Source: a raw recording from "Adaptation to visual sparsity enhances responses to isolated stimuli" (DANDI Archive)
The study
The authors image genetically targeted neurons of the optic lobe in living, head-fixed Drosophila viewing light and dark patterns, and ask how ON (brightening) and OFF (darkening) pathways adapt to stimulus sparsity, that is, whether contrast changes are rare and isolated or dense.

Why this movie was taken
It is one of many recordings across cell types, here Tm3, ON-pathway medulla cells, expressing GCaMP6f (brighter = more calcium) in a female 2-7 days old. It was not chosen for what it shows and may be uneventful. One plane; first minute (0-59.69 s) of a 15 min recording; 195 frames, each averaging 4 raw frames, about 0.31 s apart at the stated 13 frames/s (the file also carries a conflicting rate of 3). Top: background-subtracted fluorescence. Bottom: difference from each pixel's clip median (grey none, white brighter, black dimmer), smoothed more. Stimulus identity and times, and scale, are not recorded. Large alignment jumps were undone in 50 raw frames; remaining whole-image jumps or paired black and white edges may be motion, speckle is photon noise, and faint stripes may be stray stimulus light. Bleaching was not corrected. The picture may be rotated or mirrored.

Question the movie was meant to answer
Does calcium in Tm3 neurons change during visual stimulation, and if so where, when and in which direction?

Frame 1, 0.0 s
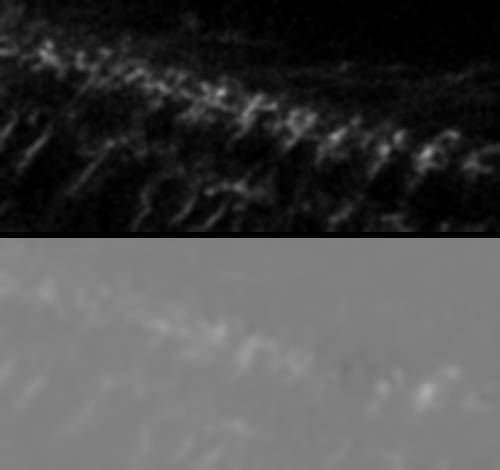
Tm3 neurons are transmedullary cells that carry the ON signal through the fly's medulla. In earlier work, L1 neurons signal darkness with glutamate and Tm3 responds with the opposite sign, raising calcium to brightening. This needs inhibition through glutamate-gated and GABA-gated chloride channels spread over several synapses, not the L1-to-Tm3 contact alone (PMC6845231). Tm3 takes input in layers M1 and M5, gives output in M9/M10, where it excites direction-selective T4 dendrites, and sends its axon on to the lobula. The experiment asks how the calcium these cells produce, read by GCaMP6f, depends on contrast changes being rare or dense.

Here the arbors form a thick sloping row of tufts, some spaced like columns, with parallel neurites running to a fainter, thinner set of branches and on past it. In another Tm3 fly whose cell bodies are in view, a thick band lies farthest from the cell bodies with a thinner band beside it. The row is therefore probably M9/M10 and the second branches M5, though orientation and scale are not recorded.

Most tufts sit modestly above their clip median, one near an end of the row clearly more so, while a small patch between tufts is slightly below. Calcium is probably somewhat raised and uneven across columns. Later bleaching could explain the broad part but less easily the strong single tuft.

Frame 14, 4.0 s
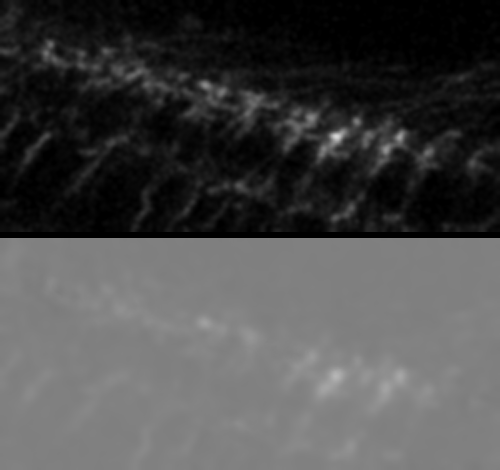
Calcium rises quickly in many Tm3 arbors and then drains slowly, most likely because these cells were depolarized by a brightening in their receptive fields. Within 0.6-0.9 s most of the row brightens; the strongest tufts stay high until about 2.2 s before falling to only modestly above their medians by 4.0 s. The fainter second branches and connecting neurites rise and fall too, so the signal spans both arbor levels.

The response differs by column. A stretch between two active groups falls to its median, while the tuft that was already bright at 0.0 s peaks by 0.9 s and fades sooner than its neighbours. One neighbour peaks twice, near 0.9 and 2.2 s, and rises again slightly at 3.1 s. Different patches of visual field were probably driven at different times. Two other Tm3 flies also show uneven, column-specific rises in the first seconds of recording, which favours a shared stimulus, and uneven timing among tufts that keep their shape argues against stray light or bleaching. A fall lasting over 2 s outlasts GCaMP6f's usual decay; the repeated small rises suggest lingering or staggered input.

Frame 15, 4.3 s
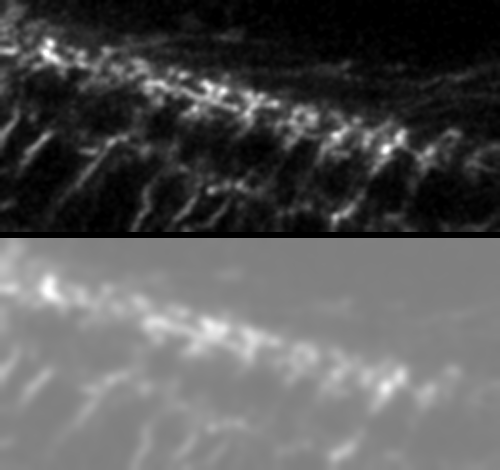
A second, wider calcium rise sweeps through the Tm3 population within one 0.31 s step, probably because a new brightening depolarized many columns almost together. Tufts along most of the row jump above their medians, most strongly at one end and in the middle, where they had been only slightly raised at 4.0 s. The neurites and the second set of branches brighten in the same step, so calcium rises at both arbor levels without a resolvable delay, as expected if depolarization spreads quickly through these thin cells and opens calcium channels in each compartment.

The columns do not simply repeat the first response. The tuft that was strongest at 4.0 s gains only a little, while its neighbours roughly double or triple their excess over median, and the columns at the far end barely join. Tufts already raised may have little room to rise, or a locally weaker drive may reach them. The tissue is not measurably displaced between the two frames, so a rise this widespread reflects calcium.

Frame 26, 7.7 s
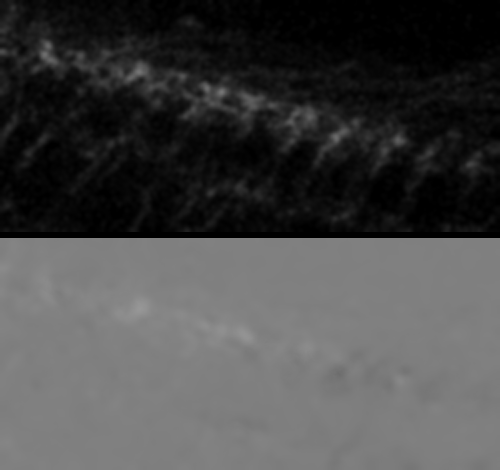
Tm3 calcium completes one population transient and fires a second, probably because brightening drove most columns twice about 2.2 s apart. After 4.3 s the tufts fall sharply within 0.6 s and are near their medians by 5.5 s. Calcium is up again along the row by 6.2 s, is highest near 6.5 s, and is almost back to median by 7.7 s. Neurites and second branches follow the same course.

These falls are close to what GCaMP6f's decay would allow, so calcium entry probably stops soon after each rise. Either darkening restores L1's glutamatergic inhibition, or Tm3's own response is transient, as described in earlier work. Since these cells can clear calcium this fast, the slow fall before 4.0 s is better explained by lingering or staggered input than by slow clearance.

The second transient has a similar peak, but tufts at one end of the row, weak at 4.3 s, now join clearly. One tuft dips slightly below its median between transients; suppression or a small focus shift could explain that.

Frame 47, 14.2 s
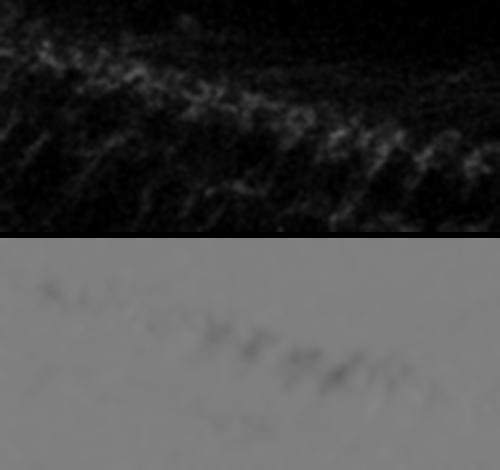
Tm3 calcium keeps cycling across the whole row, probably because a full-field or wide brightening now recurs regularly. Calcium peaks at 8.3, 10.5 and 12.6 s and is near or below its median at 9.8, 11.7-12.0 and 13.8-14.2 s. With the earlier peaks at 4.3 and 6.5 s, this gives a period of about 2.1 s. Two other Tm3 flies cycle at the same times of their recordings, so a shared stimulus explains the rhythm far better than an internal oscillator. Each dim phase probably reflects inhibition returning in darkness, or the end of a transient ON response.

Each rise includes neurites and second branches. The peaks become lower from 8.3 to 12.6 s, but the troughs fall as well, so the step from trough to peak stays about the same. The columns therefore keep responding equally, while residual calcium, bleaching or focus lowers the level beneath; this gives no clear sign of adaptation.

One tuft shows a dark edge beside a bright one at 11.1 and 12.9 s, so tissue shift contributes to its dips. At 14.2 s several middle tufts dip without bright partners. They may simply be nearer rest, since repeated responses raise the median, though inhibition or slight defocus is possible.

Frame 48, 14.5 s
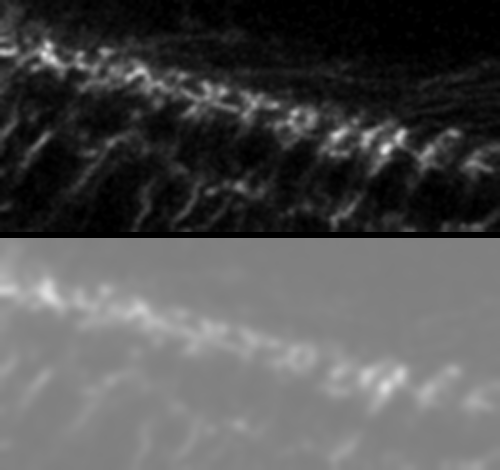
Tm3 calcium jumps across the whole row within one 0.31 s step, probably because another wide brightening released many columns from inhibition together. Every stretch of the row rises above its median, most at one end and in a cluster nearer the other. The neurites and second branches brighten in the same step, so depolarization again reaches both arbor levels without a resolvable delay.

The middle tufts that dipped at 14.2 s now rise with their neighbours, keeping their places and showing no strong dark partner edges. Their dip was therefore probably a low-calcium trough, though slight defocus then remains possible.

This rise comes about 10.2 s after the jump at 4.3 s, or five cycles of about 2.05 s. The peak is lower than at 4.3 s, but it starts from a lower level, and the step from trough to peak is as large as in the earlier cycles. The columns show no loss of response over six repeats at this interval.

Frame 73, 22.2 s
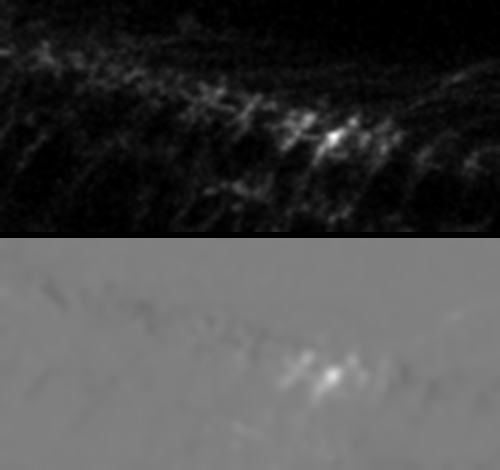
Tm3 activity changes from population-wide cycling to a calcium rise confined to a few neighbouring columns, probably because the wide brightenings stop. The whole row is low at 15.7 s and peaks once more at 16.6 s, as the roughly 2 s cycle predicts. Then no wide rise comes at about 18.7 or 20.7 s, when the next two were due. The rhythm also ends after 16.6 s in two other Tm3 flies, so the stimulus ended rather than these cells adapting away.

Two or three adjacent tufts instead climb from about 20.6 s and are strongest from 21.5 to 22.2 s, with weak brightening of nearby second branches. This slower build-up suggests sustained or accumulating input to a small patch of visual field, resembling the column-specific activity before 4.0 s. Spontaneous activity or slight defocus could contribute. The far columns' mild deficit probably reflects resting calcium beneath a median raised by earlier responses, rather than surround inhibition.

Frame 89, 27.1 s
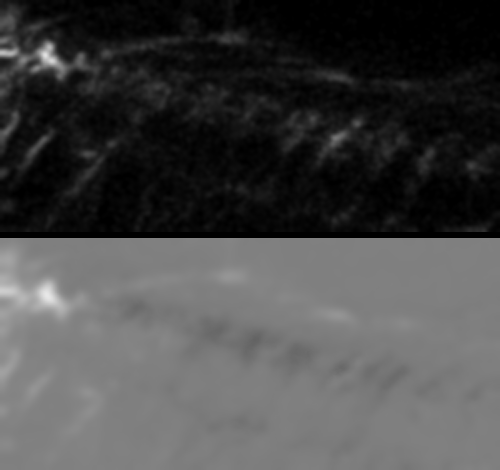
Tm3 calcium now rises in one small group of columns after another rather than across the whole row, probably because separate patches of visual field brighten at different times. The group active at 22.2 s loses most of its signal by 23.1 s and flickers up again at 23.4 s, while a mid-row tuft rises briefly at 22.8 s. Columns near one end and nearby second branches are modestly raised at 24.0-25.5 s. The opposite end then climbs to a peak at 26.2 s, loses more than half of it by 26.8 s, and rises again at 27.1 s, so it is excited twice in under a second. This order skips along the row, so it fits scattered local inputs better than a travelling wave, although spontaneous activity remains possible.

At 27.1 s, neurites beneath the active end are brighter, and a thin fibre joining it on the side away from the second branches carries calcium over columns that are quiet. If the row is the output layer, this is probably an axon leaving for the lobula. The middle tufts are blurred and below median, so a focus shift could explain part of their dimness.

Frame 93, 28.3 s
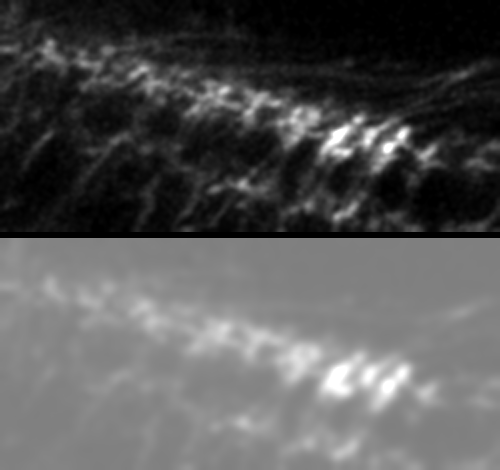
Calcium sweeps along the Tm3 row from the end already active at 27.1 s toward the other, most likely because a bright edge or bar crosses the visual field and excites retinotopic columns in turn. The front includes the next tufts by 27.4 s, mid-row by 27.7 s and groups nearer the far end by 28.0-28.3 s, while the first end fades. The second branches light up in the same order, offset along the slanting neurites that join them to the tufts, so each cell apparently carries its response to both levels. This staggered excitation is the kind of input T4 cells could compare to compute direction. An intrinsic wave is unlikely, because two other Tm3 flies also fire at about 27-29 s of their recordings.

Tufts ahead of the front were about a quarter to a half dimmer than a few seconds before, then rise in place with sharp detail. The dimming scales with each tuft's brightness, as low calcium or a slight focus change would cause, and as background subtraction would not. Alignment fill hides the endmost far columns at 27.4-27.7 s.

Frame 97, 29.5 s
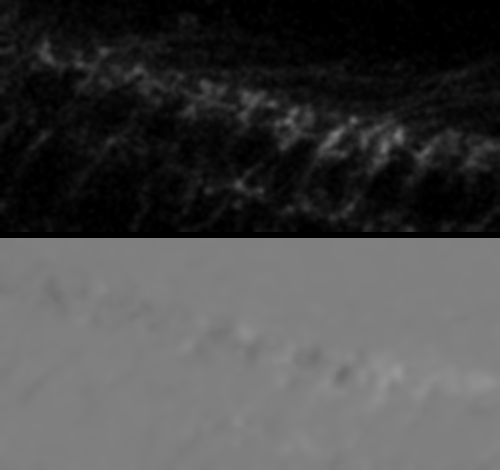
The Tm3 population finishes the sweep and shuts down column by column, most likely because the moving bright bar or edge leaves the mapped part of the visual field. The last tufts at the far end peak only at 28.6 s, while columns already passed are losing calcium. The starting end is near its median by 28.9 s and below it by 29.2 s, mid-row follows over 29.2-29.5 s, and the far end stays slightly raised longest. Recovery in the same order as activation strengthens the moving-stimulus reading.

The strongest tufts lose about half of their signal in 0.4-0.7 s, so calcium entry probably stops soon after the front passes and much of the fall is GCaMP6f's own decay. Either a bar's trailing edge restores inhibition, or Tm3's response to an edge is transient. Second branches and neurites fade over the same second. At 29.5 s, small dark patches beside bright ones within mid-row tufts more likely reflect slight tissue shift than inhibition.

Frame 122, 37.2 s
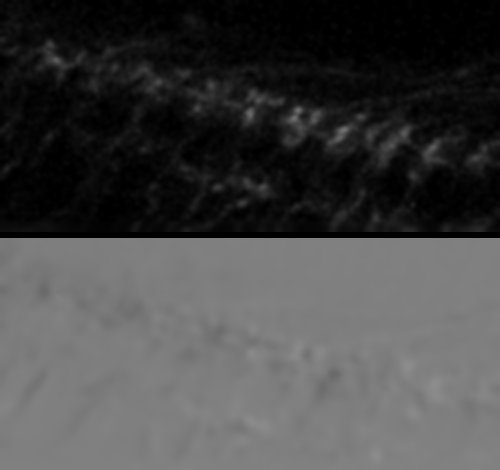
Tm3 activity falls back to small, brief calcium rises in parts of the row, probably because weak or local brightenings replace the moving stimulus. The last columns reached by the sweep lose their remaining signal by 30.8 s. From about 31.4 to 32.6 s a modest rise appears in mid-row tufts and slightly lifts some second branches, while the end where the sweep began only returns to near its median and the far end stays below. It is gone by 33.2 s. At 34.8 s, one tuft that also brightened at 32.0 s stands out, and at 35.7 s a run of adjacent tufts nearer the far end rises briefly. Repeated local input or spontaneous activity could do this.

The tissue is displaced slightly but steadily from about 31 s to 37.5 s, so small differences here are less certain: the striped bright and dark edges in far-end tufts at 36.0 s, and the dim neurites near the starting end from 32.0 s, fit tissue shift, focus change or resting calcium better than active inhibition. By 37.2 s most columns are near or below median.

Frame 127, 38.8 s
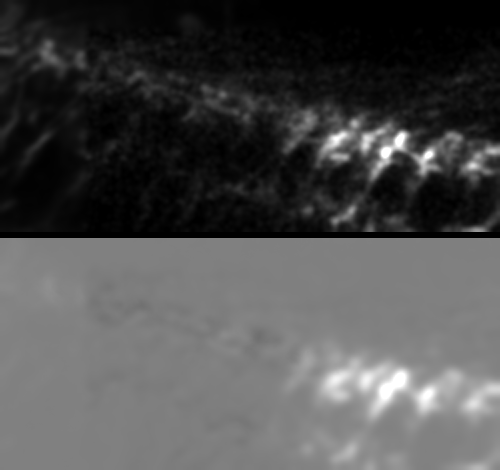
Calcium builds up from one end of the Tm3 row toward the middle, the end away from the dim neurites noted at 37.2 s, most likely because a bright edge or bar begins to enter the visual field there. Faint rises begin at 37.5 s, and the endmost tuft is clearly up by 37.8 s. Its neighbour follows at 38.2-38.5 s, and by 38.8 s the next groups inward jump strongly. This recruitment in order is what a moving front would give. One tuft several columns inward breaks the order: it flares at 38.2 s and partly fades by 38.5 s before rising again, which fits a separate local input.

At 38.8 s, a neurite below the brightest tufts and the second branches beneath them also brighten, so the strongest excitation again reaches both arbor levels.

The fly's brain shifted at 38.2 s: mid-row shows paired dark and bright edges, and the smooth strip at the other end is alignment fill, so activity there cannot be read. Shift may have exaggerated the flare, but the early onset and differing tufts favour calcium.

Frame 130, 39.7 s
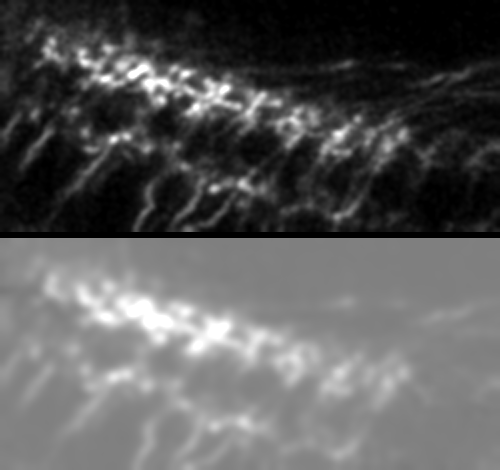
Calcium sweeps along the Tm3 row in the reverse direction to the 27-28 s wave, most likely because a bright edge or bar now crosses the visual field the opposite way. From the end active at 38.8 s, the front recruits mid-row by 39.1-39.4 s and strongly lights the far columns by 39.7 s, while the first tufts fade. Tm3 thus responds to both directions, as expected of a T4 input that is not itself direction selective. An intrinsic wave would have to reverse, and two other Tm3 flies respond at about 39-41 s too, making it unlikely.

Second branches light up in the same order, offset along slanting neurites, and the neurites continuing past them brighten at 39.4-39.7 s, so calcium fills a long stretch of each cell. Thin fibres on the opposite side brighten with columns some distance away rather than with the tufts they lie over. They therefore run obliquely from the active columns; if the row is the output layer, they are probably axons entering the chiasm on their way to the lobula.

Alignment fill hides the endmost far tufts' exact onset.

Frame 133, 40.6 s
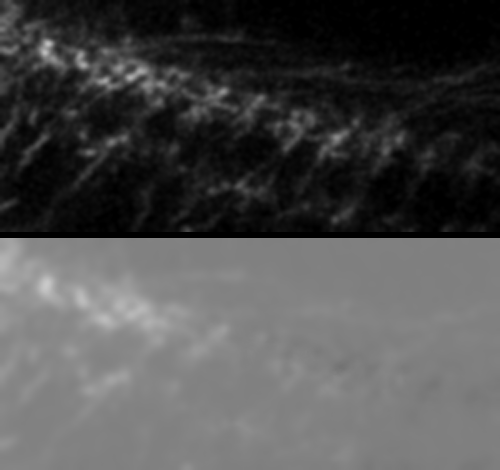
The Tm3 population completes the reverse sweep and shuts down in the order it was recruited, most likely because the bright edge or bar leaves the mapped visual field. By 40.0 s the far-end tufts are strongest while the columns excited first are fading. Mid-row then loses most of its signal by 40.3-40.6 s, leaving only the far end modestly raised. Each column again falls by half in about half a second, so calcium entry probably stops soon after the front passes.

The second branches and continuing neurites of the far columns stay bright or brighten at 40.0 s as those of mid-row dim, keeping both arbor levels linked. On the opposite side, a thin fibre nearer the far end becomes clearer at 40.0-40.3 s. The endmost columns also peak at about 40.0-40.3 s, so this fibre probably runs from them and carries their calcium without any special delay.

The endmost far tufts emerge from the alignment fill at 40.0 s already raised, so their onset remains unknown.

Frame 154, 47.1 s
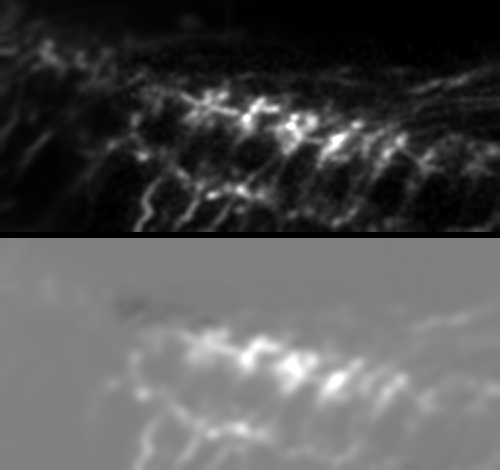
Tm3 neurons rest for several seconds and then fire another strong wave across their columns, most likely because a bright edge or bar crosses the visual field in the same direction as at 38-40 s. From 41.8 to 45.8 s the row lies slightly below its median with little change, so this is probably near resting calcium. By 46.2 s tufts near the end that started the previous sweep are strongly active; by 47.1 s they have faded partly while mid-row is brightest. A repeat in the same direction after a quiet gap, with two other Tm3 flies responding in the same seconds of their recordings, fits an external stimulus.

Second branches shift with the tufts, offset along the slanting neurites, and the neurites continuing past them fill with calcium. On the opposite side, fibres over the starting end brighten at 46.8-47.4 s, together with tufts several columns further in, so they probably run obliquely from those columns.

Tissue shift may contribute to the dark patch ahead of the front, and alignment fill makes the far end unreadable.

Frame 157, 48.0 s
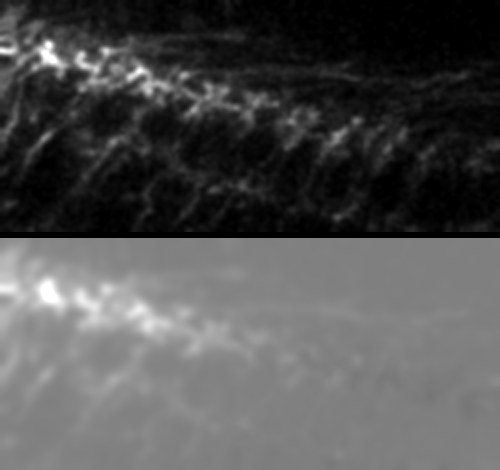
Tm3 neurons carry the wave to the far end of the row while the columns behind shut down, most likely because the bright edge or bar moves on across the visual field. The front leaves mid-row by 47.4 s, reaches the far groups by 47.7 s, and the endmost tufts are strongest at 48.0 s, when the starting end is back near median. Mid-row loses most of its signal within about 0.6-0.9 s, so each column again receives only a brief excitation. This closely repeats the order and the pace of the sweep at 38-40 s, about 1.5 s from one end to the other.

Second branches and continuing neurites under mid-row dim as those of the far groups brighten by 47.4-47.7 s, offset along the slanting neurites, so both arbor levels stay linked column by column. The dark patch ahead of the front at 47.1 s fills in, so low calcium may have added to tissue shift there.

Thin fibres on the opposite side brighten progressively nearer the far end, peaking in the same frames as the active columns they appear to join rather than those beneath them. Oblique axons would do this, though focus changes around 47.4 s could contribute.

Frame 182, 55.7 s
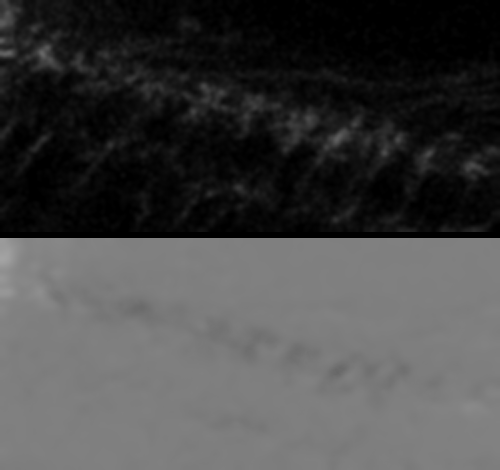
Tm3 neurons end the sweep and return to small, local calcium rises, probably because the moving stimulus has left and only weak or local brightenings remain. By 49.2 s the row sits at or below its median except for a trace at the far end, so even the columns excited last lose most of their calcium within about 1.2 s.

Groups toward the sweep's starting end then rise weakly by 50.5 s, and a neighbouring pair of tufts stands out at 52.6-53.5 s. One patch of second branches, offset along the slanting neurites, brightens with the pair, suggesting that the same few cells carry the signal to both levels. Neighbours on the starting-end side are dark at 53.2 s, but no more than at 49.2 s, so return to rest explains them without lateral inhibition. At 53.8-54.2 s a brief, weaker rise spreads over much of the row and its second branches, strongest a few columns from the pair.

By 55.7 s nearly all columns are quiet again. A slight brightness at the far edge could be a new local response.

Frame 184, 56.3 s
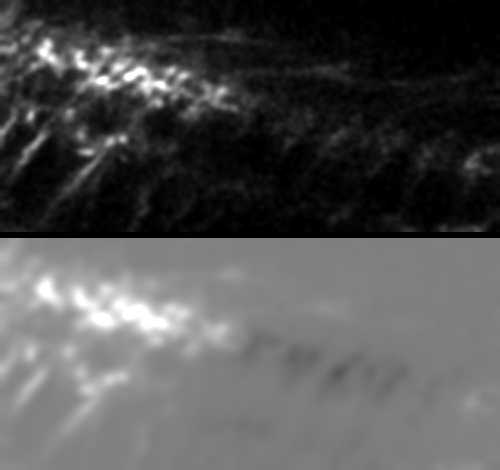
Calcium starts another sweep along the Tm3 row, now in the direction of the 27-28 s wave, most likely because a bright edge or bar again crosses the visual field that way. The front covers the first columns by 56.0 s and reaches nearly mid-row by 56.3 s, when the endmost tufts are already past their peak. The edge brightness at 55.7 s was therefore probably its beginning. Most tufts further ahead are roughly a quarter to two-fifths dimmer than in the quiet row near 43 s, so rest alone does not account for them; inhibition just ahead of a bright edge or a small focus change could.

Second branches and the neurites continuing past them light up strongly at 56.3 s with the tufts they join along slanting neurites, so excitation again reaches both levels.

On the opposite side, one thin fibre brightens by 56.0 s together with the first tufts, and another by 56.3 s, both lying over columns still quiet. Fibres running obliquely from the active columns would do this, most likely axons on their way out of the medulla.

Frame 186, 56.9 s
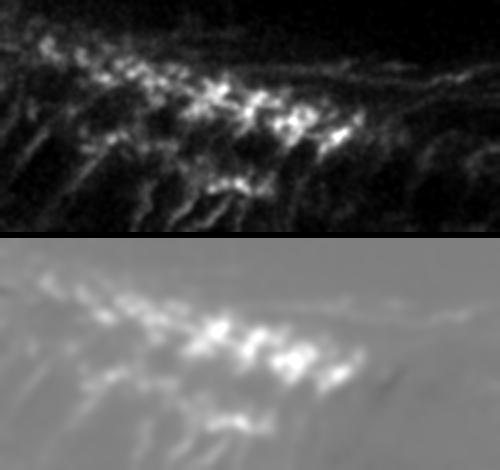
Tm3 neurons carry the wave through mid-row toward the far end, most likely because a bright edge or bar keeps moving across the visual field and releases successive columns from inhibition. By 56.6 s calcium peaks in mid-row tufts. By 56.9 s the next groups are strongly active, while the columns excited first have lost much, though not all, of their signal.

Some of the darkest tufts ahead of the front at 56.3-56.6 s are among the brightest at 56.9 s, so their deficit looks more like low calcium than lost focus. Because it is deeper than in the quiet row near 43 s, active inhibition is possible, though a small, brief focus change cannot be excluded.

Second branches and continuing neurites beneath mid-row brighten at 56.6 s, and the branches strengthen by 56.9 s as those of the starting columns fade, keeping both levels linked along slanting neurites. On the opposite side, fibre brightness also advances, still lying over quiet columns, as oblique axons from the active columns would. Alignment fill hides the far end at 56.6 s.

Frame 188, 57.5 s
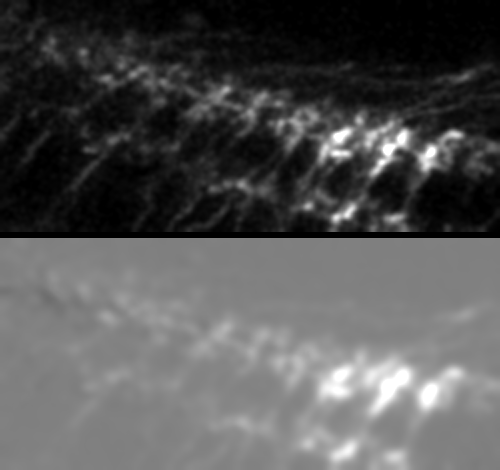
Tm3 neurons carry the wave into the far columns and let calcium fall behind it, most likely because the bright edge or bar reaches the last mapped part of the visual field. By 57.2 s the front recruits the next tufts, and by 57.5 s three far groups are the strongest in the row, while mid-row falls to only modestly above median. The crossing takes about 1.5 s, much like the sweep at 27-28 s in the same direction, which favours a repeated stimulus over an intrinsic wave. The dark patch ahead of the front at 56.9 s fills in, again favouring low calcium there.

Bright neurites now run from individual far tufts to second branches that light up by 57.2-57.5 s, direct support for the same cells carrying excitation to both levels. On the opposite side, oblique fibres nearer the far end brighten in the same frames as the mid-row fibres fade. They show no clear delay after the columns they appear to serve, as expected of axons filled by the same depolarization, though a small focus change could help.

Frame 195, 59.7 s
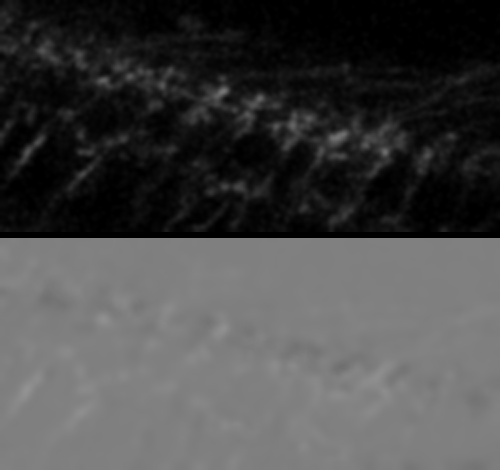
Tm3 neurons shut down the last active columns, most likely because the bright edge or bar has left the mapped visual field and calcium entry has stopped. No further columns join after 57.5 s. The three far groups lose about a third of their signal by 57.8 s, remain moderately raised at 58.5 s, and are close to median by 59.1-59.4 s. In some of these tufts the tail is longer than after earlier sweeps, so a larger calcium load or weak lingering input may add to GCaMP6f's decay. Second branches and connecting neurites fade over the same period. The opposite-side fibres dim with the far tufts by 58.2-58.5 s, again without a resolvable delay.

By 59.7 s the row is quiet, with only a mottled difference that suggests slight tissue shift. Neurites near the starting end are sharper and above median from 58.5 s while their tufts are not, so focus drift is likelier than activity. Their recovery also makes bleaching an unlikely cause of their dimness at 32-37 s.

